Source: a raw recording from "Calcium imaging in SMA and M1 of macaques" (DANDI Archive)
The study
The authors express the calcium indicator GCaMP6f by AAV, preferentially in projection neurons, in deep layers of the supplementary motor area (SMA) or primary motor cortex (M1) of four rhesus macaques. They image through an implanted gradient-index lens with a head-mounted one-photon miniscope while the awake animal rests or reaches to touchscreen targets.

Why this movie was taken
It is one of many recordings collected to compare activity at rest and during reaching. Here monkey F (female, 5 years) is at rest with no task or stimulus; the site is SMA. Left: raw fluorescence, mostly out-of-focus glow. Right: the same field as local dF/F above each pixel's 25th percentile in the clip, with diffuse background removed by a spatial band-pass, on a fixed scale from 0 (black) to +1.8% (white). Active neurons would appear as bright spots; fine speckle is noise, and tissue movement can outline vessels or steady spots. The clip is a 29.8 s excerpt (raw frames 4853-5152 of 6114, 10 per second), two averaged per frame (0.2 s), pixels binned 4x4. One dropped frame was replaced; motion and bleaching are uncorrected. Spatial scale is not recorded; the view may be rotated or mirrored.

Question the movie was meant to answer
At rest, do SMA neurons in this field show calcium changes, and if so where, when and in what relation to each other?

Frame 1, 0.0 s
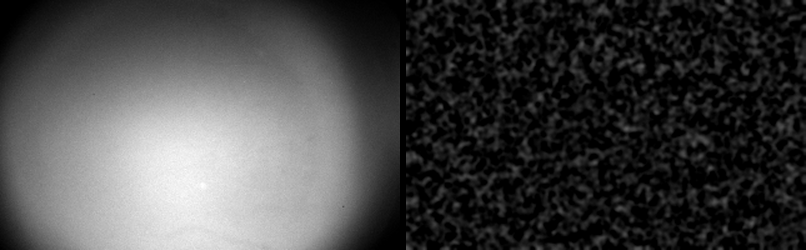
The deep layers of the supplementary motor area contain pyramidal projection neurons that send axons to M1, striatum, brainstem and spinal cord, and help to plan and sequence movement. Local interneurons and ascending input from thalamus and other cortex shape their firing. Here AAV has delivered GCaMP6f preferentially to such projection cells. When one fires, voltage-gated channels admit calcium, which binds the sensor and brightens it; in other preparations the signal rises within roughly a tenth of a second and decays over several tenths or longer, so a burst should appear as a soma-sized spot that outlasts a single frame. With the monkey at rest, the experiment asks whether these neurons still fire, and whether singly or together.

At this moment no neuron stands out as active. The dF/F map holds only faint, fine speckle of similar strength even where the lens delivers little light, which fits noise better than cells. The raw glow is mostly pooled fluorescence from out-of-focus tissue, so weak or sparse spiking could be hidden within it. One compact bright point in the raw image has no matching dF/F signal; it may be a strongly labelled cell or debris, but it is not reporting a calcium rise now.

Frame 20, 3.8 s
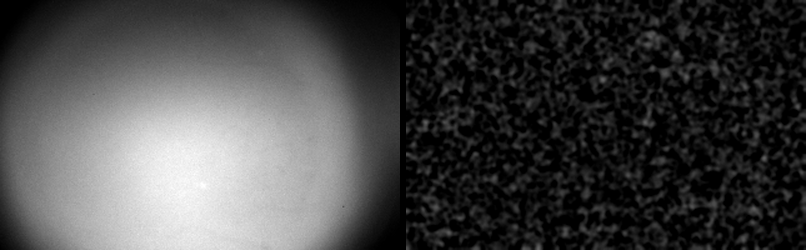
Over these four seconds of rest, no SMA projection neuron produces a calcium rise that can be separated from noise. A few slightly stronger, soft patches appear, one near 2 s, another at the field's edge near 3.2 s and a faint one now. They lie in different places, and neither earlier patch is still there at the next sampled moment, so none can yet be called a cell firing. The present patch would become more convincing if it brightened or recurred at the same place.

Quiet GCaMP6f does not mean silent neurons. In other recordings, resting motor-area cells often fire at low, irregular rates, and isolated spikes admit little calcium, which buffers, pumps and exchangers soon remove. Such signals would probably be lost in the pooled out-of-focus glow. What the movie does argue against is a strong, synchronous burst across many in-focus cells. The compact bright point stays steady, more like constant fluorescence than activity.

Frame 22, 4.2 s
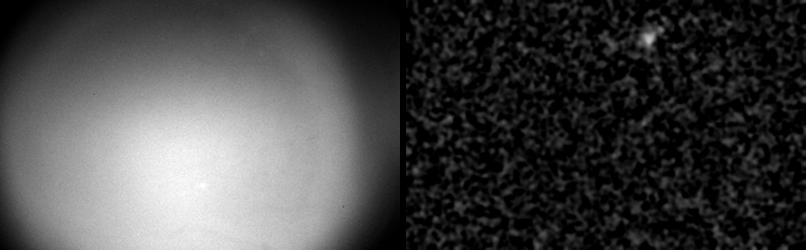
One SMA projection neuron now appears to be firing while the monkey rests. The faint patch at 3.8 s was probably the start of its calcium rise: it strengthens at the same place by 4.0 s and condenses by 4.2 s into a compact spot well above the speckle. Growth over 0.4 s suggests several spikes close together, each admitting calcium before pumps and exchangers clear the last, though GCaMP6f's own binding kinetics and the 0.2 s averaging also smooth the rise. Spike number cannot be read from this.

The signal reaches only around 1%, probably because constant out-of-focus fluorescence dilutes the cell's own larger change. Tissue movement is an unlikely cause, since neither vessels nor the steady bright point light up with it. A faint extension on one side may be a second, adjoining source just starting; no cell elsewhere brightens. The pooled raw glow has also risen by nearly 1% since about 3 s, which could be weak activity spread over many out-of-focus cells, or blood flow or slight depth movement. A decay over the next several tenths of a second would support firing.

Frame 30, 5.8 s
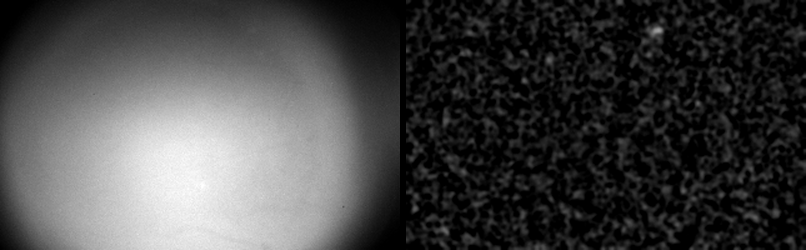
Two neighbouring sources, probably two SMA projection neurons, take part in this resting event. The first keeps rising to a peak of about 1.5% at 4.6 s. The extension hinted at beside it at 4.2 s becomes a distinct second source by 4.6 s and is the brighter of the two from 4.8 s, so its peak trails the first by only about 0.2 s. The first has largely faded by 5.4 s, while the second is still at about half its peak near 5.7 s.

This staggered rise and decay fit spike-driven calcium entry followed by clearance, slowed by GCaMP6f's unbinding. The pair might share excitatory input or be connected, but one overlap cannot show either. A soma and its dendrite remain possible, although back-propagating spikes would normally reach both within milliseconds. Sideways tissue shift is unlikely because the steady bright point holds its place.

No other compact source lights up, but the raw glow rises across the whole field by about 1.4%, peaking at 4.6-4.8 s and subsiding by 6 s. In other one-photon recordings such background mixes out-of-focus and neuropil activity with blood flow and depth drift [PMC5871355], so widespread weak activity is possible but not shown.

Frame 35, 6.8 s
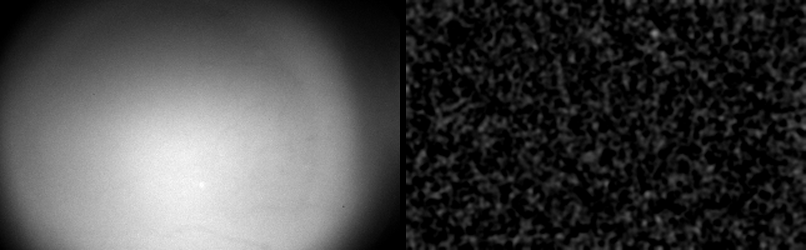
The second SMA source is still winding down, and slowly: its calcium signal stays clearly above the speckle through 6.4 s, weakens by 6.6 s, and is only a weak point at 6.8 s, about two seconds after its peak. The first source has already returned close to rest.

In other preparations, GCaMP6f falls by half within a few tenths of a second after brief firing. This cell took about a second to halve, which suggests that it kept adding spikes while pumps and exchangers cleared calcium, or that a large initial load was slow to leave. The signal at 6.0 s is not clearly stronger than at 5.8 s, so renewed spiking is not shown.

No other source joins in, and the pooled glow has sunk slightly below its level before the event. If this cell excites labelled neighbours, it did not drive any of them strongly enough to be detected here, and the compact activity remains local.

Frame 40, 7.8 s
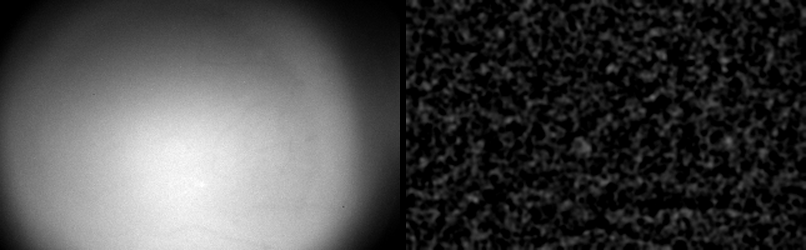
The second SMA source has nearly returned to its resting calcium level. A weak point recurs at its place, most clearly at 7.2 s, and is still just detectable at 7.6 s but hardly at 7.8 s. Because the spot keeps returning to one location, it is more likely a cell than random speckle. Its tail spans nearly three seconds, probably through a few late spikes or slow calcium clearance. A small spot beside it at 7.0 and 7.2 s could be a neighbouring cell or process, but it is too weak and brief to count as renewed firing.

Elsewhere, a soft patch nearer the middle of the field builds at one place from about 7.4 s and is strongest at 7.8 s. Growth over 0.4 s hints at another neuron, perhaps a deep one, adding spikes. The steady bright point has slipped slightly sideways since about 6.5 s but remains compact, so a small tissue drift could contribute while gross defocus is unlikely. Persistence at that place would favour spiking. No coordinated burst is visible.

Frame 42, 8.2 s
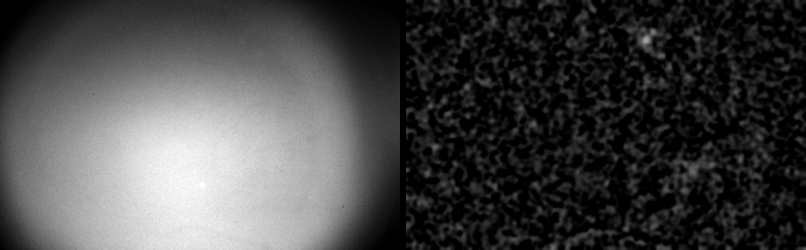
The first SMA neuron of the 4-5 s event has probably just fired again while the monkey rests. At 8.2 s a compact, roughly soma-sized spot stands clearly above the speckle at the place where that source lit up, within a fraction of its width. Little is there at 8.0 s. A rise within one 0.2 s frame suits a short burst admitting calcium faster than pumps and exchangers clear it. The signal is less than half its earlier peak, so fewer spikes probably contributed. Its neighbour does not rise with it, which argues against the two being parts of one cell.

A broader, weaker patch lies well away in brighter tissue, with a fainter haze there at 8.0 s. It might be a deeper neuron blurred by out-of-focus light, or local neuropil. The two could share input, but near-coincidence alone cannot show it. A faint arc along a vessel-like line fits the slight sideways drift of the tissue, which weakens the case for the patch more than for the spot.

The mid-field patch at 7.8 s was gone by 8.0 s, faster than calcium usually clears, so it is best not counted as firing.

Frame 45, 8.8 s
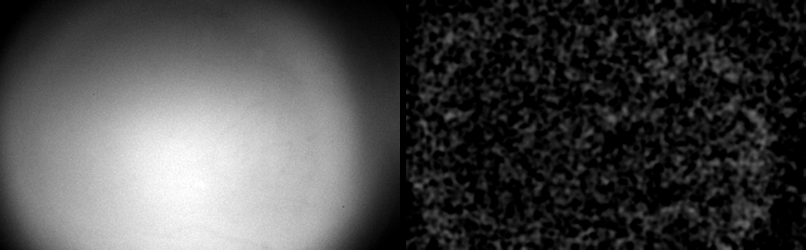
The SMA neuron that fired again at 8.2 s is past its calcium peak. Its spot is weaker at 8.4 and 8.6 s and close to the speckle by 8.8 s, still at one place. This persistence supports a brief burst in a real cell, with pumps and exchangers then removing the calcium and GCaMP6f releasing it.

Meanwhile the whole field brightens: the pooled raw glow climbs from 8.0 s to about 2% above its resting level at 8.8 s. The steady bright point seems washed out mainly because the glow around it reaches the top of the display range, and vessel-like lines keep their contrast, so gross defocus is not supported. The glow could be weak activity summed over many out-of-focus cells and neuropil, but in other one-photon recordings blood flow and depth drift also produce such background [PMC5871355]. The haze along the illuminated rim is probably this brightening showing through where the field's light falls off, rather than many separate cells firing there.

The broad patch seen at 8.2 s had dispersed by 8.4 s, so it is not a likely second active source.

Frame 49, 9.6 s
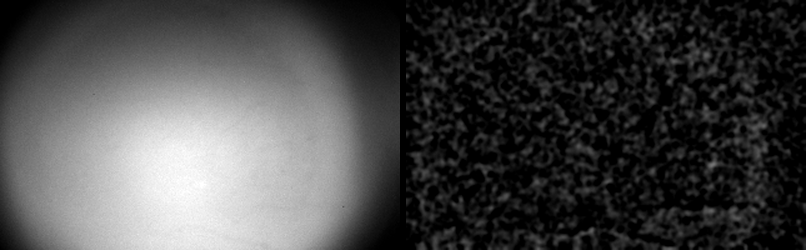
No SMA neuron fires strongly enough here to be separated clearly from noise, and the cell that fired at 8.2 s shows no second burst. A weak tail at its place lasts to about 9.2 s and is near the noise limit by 9.6 s, so its calcium has probably been cleared close to rest.

One weak candidate remains, toward the haze-covered rim: a small patch at 9.0 s recurs at nearly the same place at 9.2 s, is weaker at 9.4 s, and is a faint point at 9.6 s. Recurrence at one place hints at a cell firing a few scattered spikes, but its brightness is close to the flicker, so it is not yet an event.

The field-wide glow holds near 2% above rest until 9.2 s and then begins to fall, and the steady bright point stands out again by 9.6 s as the glow around it dims. The rim haze follows the same course, which ties it to the pooled glow, whatever its source, rather than to particular cells. A band along a vessel-like line at 9.6 s fits the continuing slight sideways drift.

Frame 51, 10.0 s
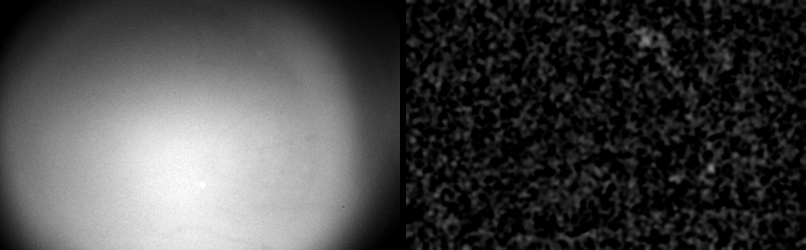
The SMA neuron that fired at about 4 s and 8.2 s is probably firing again. At 10.0 s a broad patch appears at its place, with little there at 9.8 s, as expected when a short burst admits calcium faster than it is cleared. The neighbour that accompanied it in the first event again stays silent.

The weak candidate near the rim is back as a compact point, brighter than at 9.6 s and within a small offset of the same place, but it does not stand out at 9.8 s. Calcium would not normally fall and recover that fast, so if this is one cell, its signal was probably near the noise limit until a few new spikes raised it. Its coincidence with the larger source in one frame does not show shared input.

The rim haze has weakened as the field-wide glow subsides, and the steady bright point stays compact, so neither defocus nor the glow explains a new local signal now.

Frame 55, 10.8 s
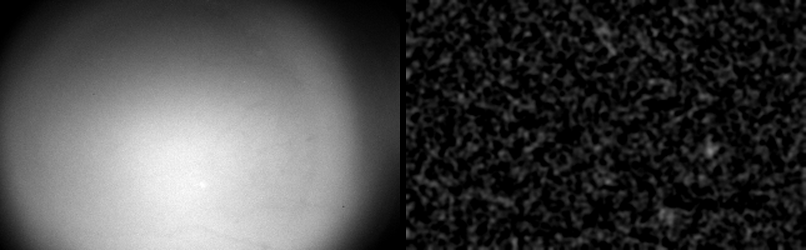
A resting SMA projection neuron near the rim is probably starting to fire. A diffuse patch appears there at 10.6 s and strengthens into a brighter, roughly soma-sized spot at 10.8 s, as expected when spikes admit calcium faster than it is cleared. It lies clearly to one side of the 10.0 s point, which vanished by 10.2 s, so that point is better not counted as the start of this event. A weaker patch nearer the field's edge stands out at 10.8 s and might be another cell.

In the dimmer part of the field, the repeatedly active neuron's third event fades in place from 10.0 s through 10.6 s and is near the noise by 10.8 s. This decay over several tenths of a second fits calcium clearance. A separate compact spot beside it appears abruptly at 10.6 s and is still visible, weaker, at 10.8 s, so another neuron there has probably fired briefly. The steady bright point stays sharp throughout. Several places active within 0.4 s could reflect shared input, but such weak, single events cannot establish it.

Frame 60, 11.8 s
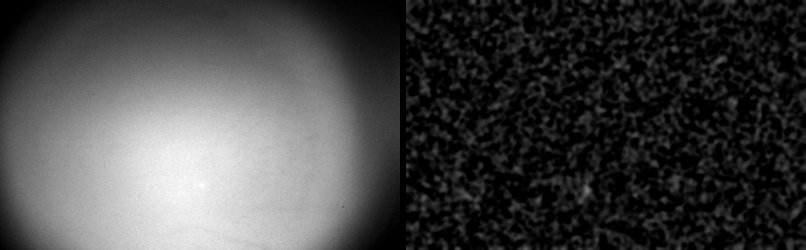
The rim neuron's calcium event was brief. Its clear spot at 10.8 s is already down to a weak trace at 11.0 s, faster than GCaMP6f usually decays, which leaves some doubt that spiking alone produced it. Small points recur near the same place, most clearly at 11.6 s, which might be residual calcium or a few further spikes, but they are close to the flicker. The patch nearer the edge is faint at 11.0 s and gone by 11.2 s, so it remains unproven as a second cell. The compact spot in the dimmer region also falls from 10.6 s to a weak trace at 11.0 s, a decay more like calcium clearance.

A vessel-like line outlined at 11.0 s fits the small sideways displacement that has lasted since about 6.5 s, but the steady bright point stays sharp and there is no sudden shift.

Another SMA neuron, beside that bright point but distinct from it, may now be starting to fire. Weak spots at its place at 11.2 and 11.6 s strengthen by 11.8 s, consistent with new spikes admitting calcium. Persistence would support firing; nothing suggests a population burst.

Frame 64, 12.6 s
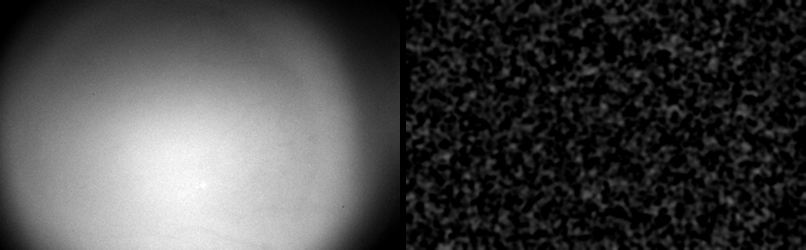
The SMA neuron beside the steady bright point did not sustain its calcium rise. Its spot at 11.8 s is mostly lost by 12.0 s, and only weak traces recur close by at 12.2, 12.4 and 12.6 s. Such a rapid loss is hard to explain by calcium clearance and GCaMP6f unbinding alone, so firing is less secure than it looked. A few spikes near the noise limit remain possible.

The tissue itself moves here. Between 12.0 and 12.4 s the steady bright point slips sideways, ending the displacement that had lasted since about 6.5 s and briefly overshooting, and it shows its own dF/F spot at 12.4 s. In the dimmer part of the field, a small elongated source appears with this shift at 12.2 s, persists at nearly the same place at 12.4 s and leaves only a faint patch at 12.6 s. Its timing makes a structure outlined by movement the likelier reading, although a brief firing cannot be excluded. No strong or shared burst is visible.

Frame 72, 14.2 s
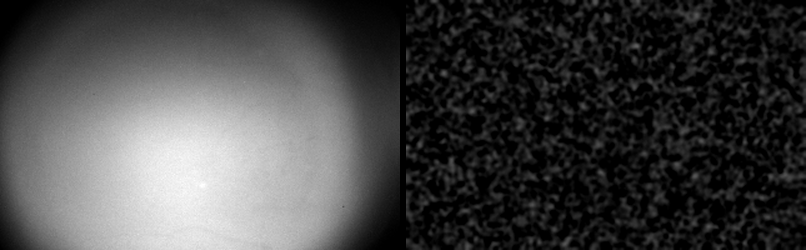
An SMA source near the field's edge in the dimmer region, probably a deep neuron or local neuropil, becomes active during this interval. A soft patch appears at 13.4 s, strengthens in place to a peak at 13.8 s, and is still detectable, weaker, at 14.0 and 14.2 s. Rise over several tenths of a second followed by a slower fall fits several spikes admitting calcium that is then cleared, and the unbroken presence across five frames makes noise an unlikely explanation even where little light arrives. The steady bright point is compact and holds its place, so movement is an unlikely cause.

Elsewhere the field is quiet. The elongated source in the dimmer region, last a faint patch at 12.6 s, is not distinguishable by 12.8 s, and neither member of the 4-7 s pair nor the rim neuron brightens again. Sparse spikes could still be lost in the out-of-focus glow. So far, the more convincing activity has come in brief, local episodes separated by quiet, not as a shared rhythm across the field.

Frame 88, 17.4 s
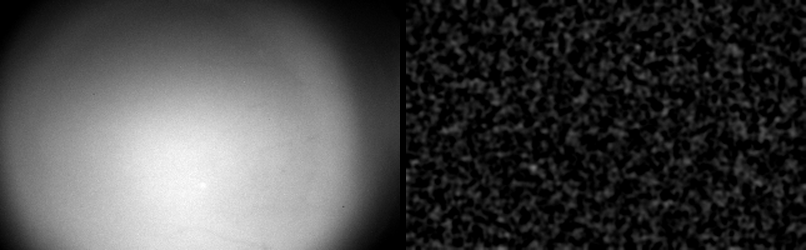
The source at the edge of the dimmer region, probably a deep SMA neuron or local neuropil, fires again before its first calcium rise has fully cleared. Its soft patch dips at 14.4 s, climbs to a second peak at 14.8 s, and stays in nearly the same place through 15.4 s before fading by about 16.0 s. Two peaks a second apart within one continuous signal fit spikes that renew calcium before pumps and exchangers remove it. The steady bright point stays in place and fairly compact, which argues against gross movement, although local tissue motion cannot be excluded.

The field is otherwise quiet, apart from a weak patch near 15.6 s that appears only intermittently. At 17.4 s a compact spot appears in the well-lit tissue, separate from the steady bright point and with no clear precursor at 16.8 s. Another projection neuron may be starting to fire, but only persistence at that place would establish it. Nothing suggests shared activity.

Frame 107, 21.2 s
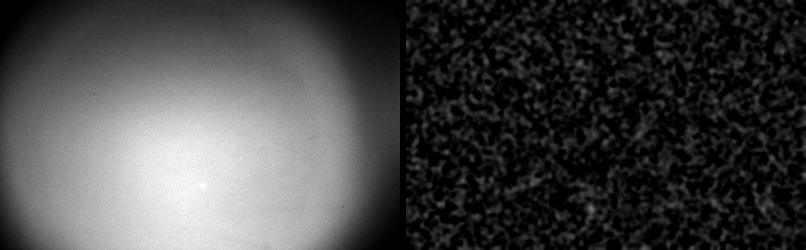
A deep SMA neuron, or a patch of local neuropil, probably becomes active during this interval. Between the well-lit centre and the rim, a broad, soft patch is faint at 18.6 s, stronger in nearly the same place from 18.8 to 19.2 s and lost by 20.0 s. A rise and loss over about a second fit several spikes admitting calcium that is then cleared, with overlying tissue scattering the light. The raw bright point stays compact and no vessel-like line lights up with the patch, so movement is a less likely cause.

The compact spot at 17.4 s is already gone at 18.0 s, so it does not count as a neuron starting to fire.

At 21.0 and 21.2 s, another small spot holds its place near the steady bright point but separate from it. It lies more than a soma's width from the source suspected at 11.8 s, so it is probably a different cell. The tissue shows no jump at this time, which favours early spiking over movement, though it is still weak. Activity remains local.

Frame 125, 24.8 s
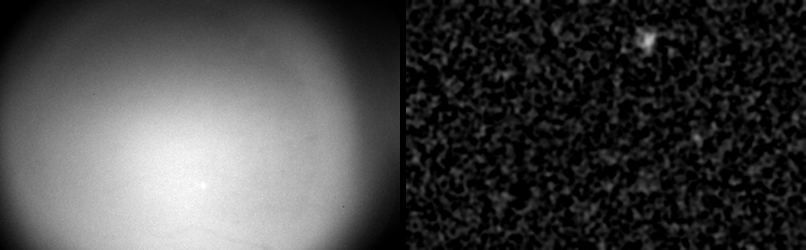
The SMA neuron that fired at about 4, 8.2 and 10.0 s has probably just fired another burst, after some 14 s of silence. Its compact signal at 24.8 s stands far above the speckle at the same place as before, whereas nothing is there at 24.6 s, so calcium entry outpaced clearance within 0.2 s. The steady bright point stays compact and no vessel-like line lights up, making movement a less likely cause. Its partner in the 4-7 s event does not light up, which supports two separate cells; a decay in place would strengthen the reading.

The small source near the bright point now looks like a real neuron: it stays at the same place from 21.0 s, is strongest at 21.6-21.8 s, and continues weakly to 23.0 s, with near-noise traces to 24.0 s. A signal lasting over two seconds is longer than one short burst should leave, so it probably added spikes while calcium was being cleared.

A weak point toward the rim at 24.8 s lies within the area of the 18.8-19.2 s patch. It may be that source active again, but shared firing is not shown.

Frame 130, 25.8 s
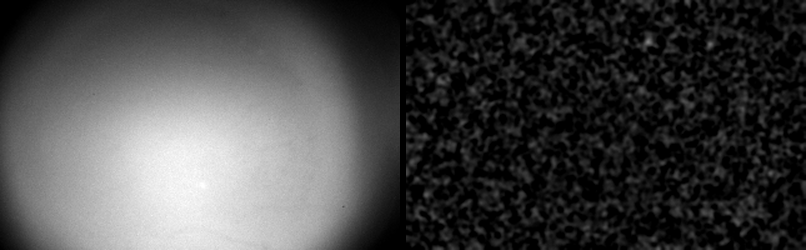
The repeatedly active SMA neuron is clearing calcium after its burst, which makes this one of the best-supported firing events in the clip. Its spot, about 1% at its peak, stays strong at 25.0 s, then weakens in place through 25.2 and 25.4 s to a faint patch at 25.6 s and a dim point at 25.8 s. Losing about half of the signal within half a second, with a weak tail, fits a short burst followed by pumping, exchange and GCaMP6f unbinding, with little further spiking. Its fall after the first event was similarly quick, whereas its neighbour took about a second to halve. The neighbour stays silent throughout, so the two can fire independently and are unlikely to be parts of one cell. The steady bright point stays compact, so defocus is an unlikely cause of the fade.

Two weaker sources briefly overlap it. The point toward the rim persists to 25.0 s, and a patch beside but separate from the bright point strengthens then; both are lost by 25.2 s. They may be neurons firing a few spikes, but they are too brief to show shared input. A new point near the decaying cell at 25.8 s is unproven.

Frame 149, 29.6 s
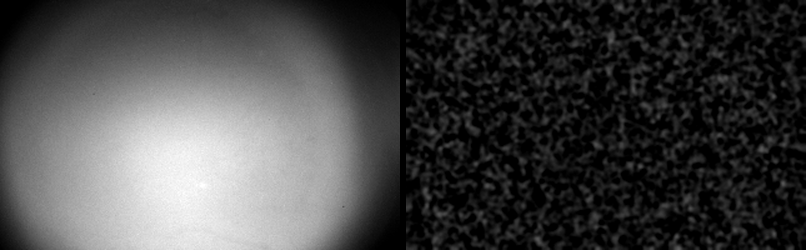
The SMA neuron that fired at 24.8 s has returned to its resting calcium level: its dim point is gone by 26.4 s, as is the new point beside it, which therefore does not count as firing. No active cell appears at 27.0 or 27.6 s.

From 28.2 to 28.8 s, several spots appear together, including two in the dimmer region, but this is probably not a shared burst. The steady bright point slips sideways over the same frames and shows its own dF/F spot, a vessel-like line is outlined, and everything returns by 29.0 s. The strongest dim-region spot lies where the elongated source appeared during the sideways shift at 12.2 s, so it is more likely a fixed structure exposed by movement than a cell. The pooled glow also rises by about 1%, with the movement as one possible cause.

Over the clip, the best-supported activity is one neuron that lights up four times, near 4, 8, 10 and 25 s, and a neighbour that joins it only the first time. Compact firing seems sparse and local. Field-wide synchrony is not shown, though the broad rises in glow near 5 and 9 s leave weak, widespread activity possible.

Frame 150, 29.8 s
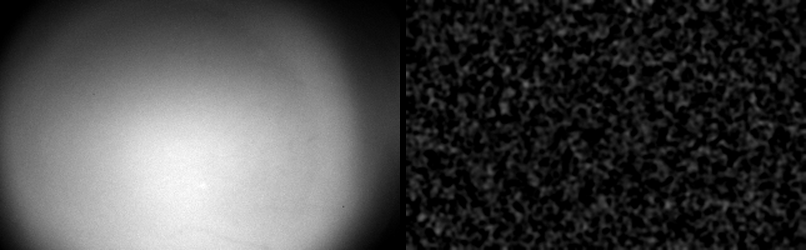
[29.8 s] No SMA projection neuron visibly fires as the clip ends. The speckle rearranges completely between 29.6 and 29.8 s, and no soma-sized spot holds its place. Calcium bound to GCaMP6f should outlast one 0.2 s step, so this pattern fits noise rather than cells switching on and off. The steady bright point stays compact, so gross defocus is unlikely to be hiding a strong burst.

The spots seen together at 28.4 s have left no lingering signal. That fits the movement explanation, although a weak, brief calcium rise could also have cleared by now.

This quiet ending supports the reading of sparse, local firing at rest, but it does not show that the neurons are silent. Isolated spikes could still be lost in the out-of-focus glow, and half a minute is too short to measure firing rates or tell whether any cells share input.

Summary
Projection neurons in deep SMA help plan and sequence movement. When one spikes, calcium enters and brightens GCaMP6f, then pumps and exchangers clear it. Over 29.8 s of rest, compact activity was sparse. One source in the dimmer region lit up four times at the same place: it rose from 3.8 s to about 1.5% at 4.6 s, and again at 8.2 s, 10.0 s and 24.8 s (about 1%). A neighbour joined only the first event, from about 4.2 s, peaked by 4.8 s and faded slowly until about 7.6 s. A second spot in the dimmer region at 10.6 s and one near the rim at 10.8 s were brief. Softer sources were active near the field's edge (13.4-15.6 s, with two peaks), between centre and rim (18.6-19.6 s) and near the steady bright point (21.0-23.0 s). The pooled raw glow rose across the whole field by about 1.4% near 4.8 s and 2% near 9 s. The spots at 28.2-28.8 s came with a sideways tissue shift and were probably movement. The clip ended quiet.

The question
The movie answers this partly. Some SMA sources show probable calcium changes at rest. The best supported is the repeatedly active source, because its signals return to one place, rise quickly and decay without a matching tissue shift; its neighbour and the sources at 13.4-15.6 s and 21.0-23.0 s are also probable. Those at 10.6, 10.8 and 18.6 s are less certain. The pair overlapped once, with peaks about 0.2 s apart, but the first source fired three more times without its neighbour, so their coupling is not fixed. Weak spots accompanied the 24.8-25.0 s event without establishing joint firing. No burst of many compact sources appeared. The field-wide glow rises could reflect weak activity in many out-of-focus cells and neuropil, but blood flow or depth drift can also cause them [PMC5871355]. Silence, firing rates and correlations remain unresolved.

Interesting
1. The first source fired four times in 25 s: three times within about 6 s, then not visibly for 14 s, then once more. This might be clustered firing at rest. Confidence is high that the signals share a place, moderate that they are one neuron, low for any pattern. Longer, motion-corrected recordings with source separation would test it; recording the same cell during reaching would show whether it is movement-related.

2. The neighbour took about a second to halve, whereas the first source halved in about half a second, both after the first event and at 24.8 s. They may differ in spike trains, calcium buffering or GCaMP6f level. Confidence is moderate in the difference, low in its cause. Simultaneous electrical recording and calcium imaging could separate these.

3. The field-wide glow rose during the first source's first two events, but its later rise at 28.6 s came without that source. Shared input to many cells, blood flow or movement could explain this. Confidence is high in the glow changes, low in their cause. A calcium-independent reference channel would separate neural activity from the others.

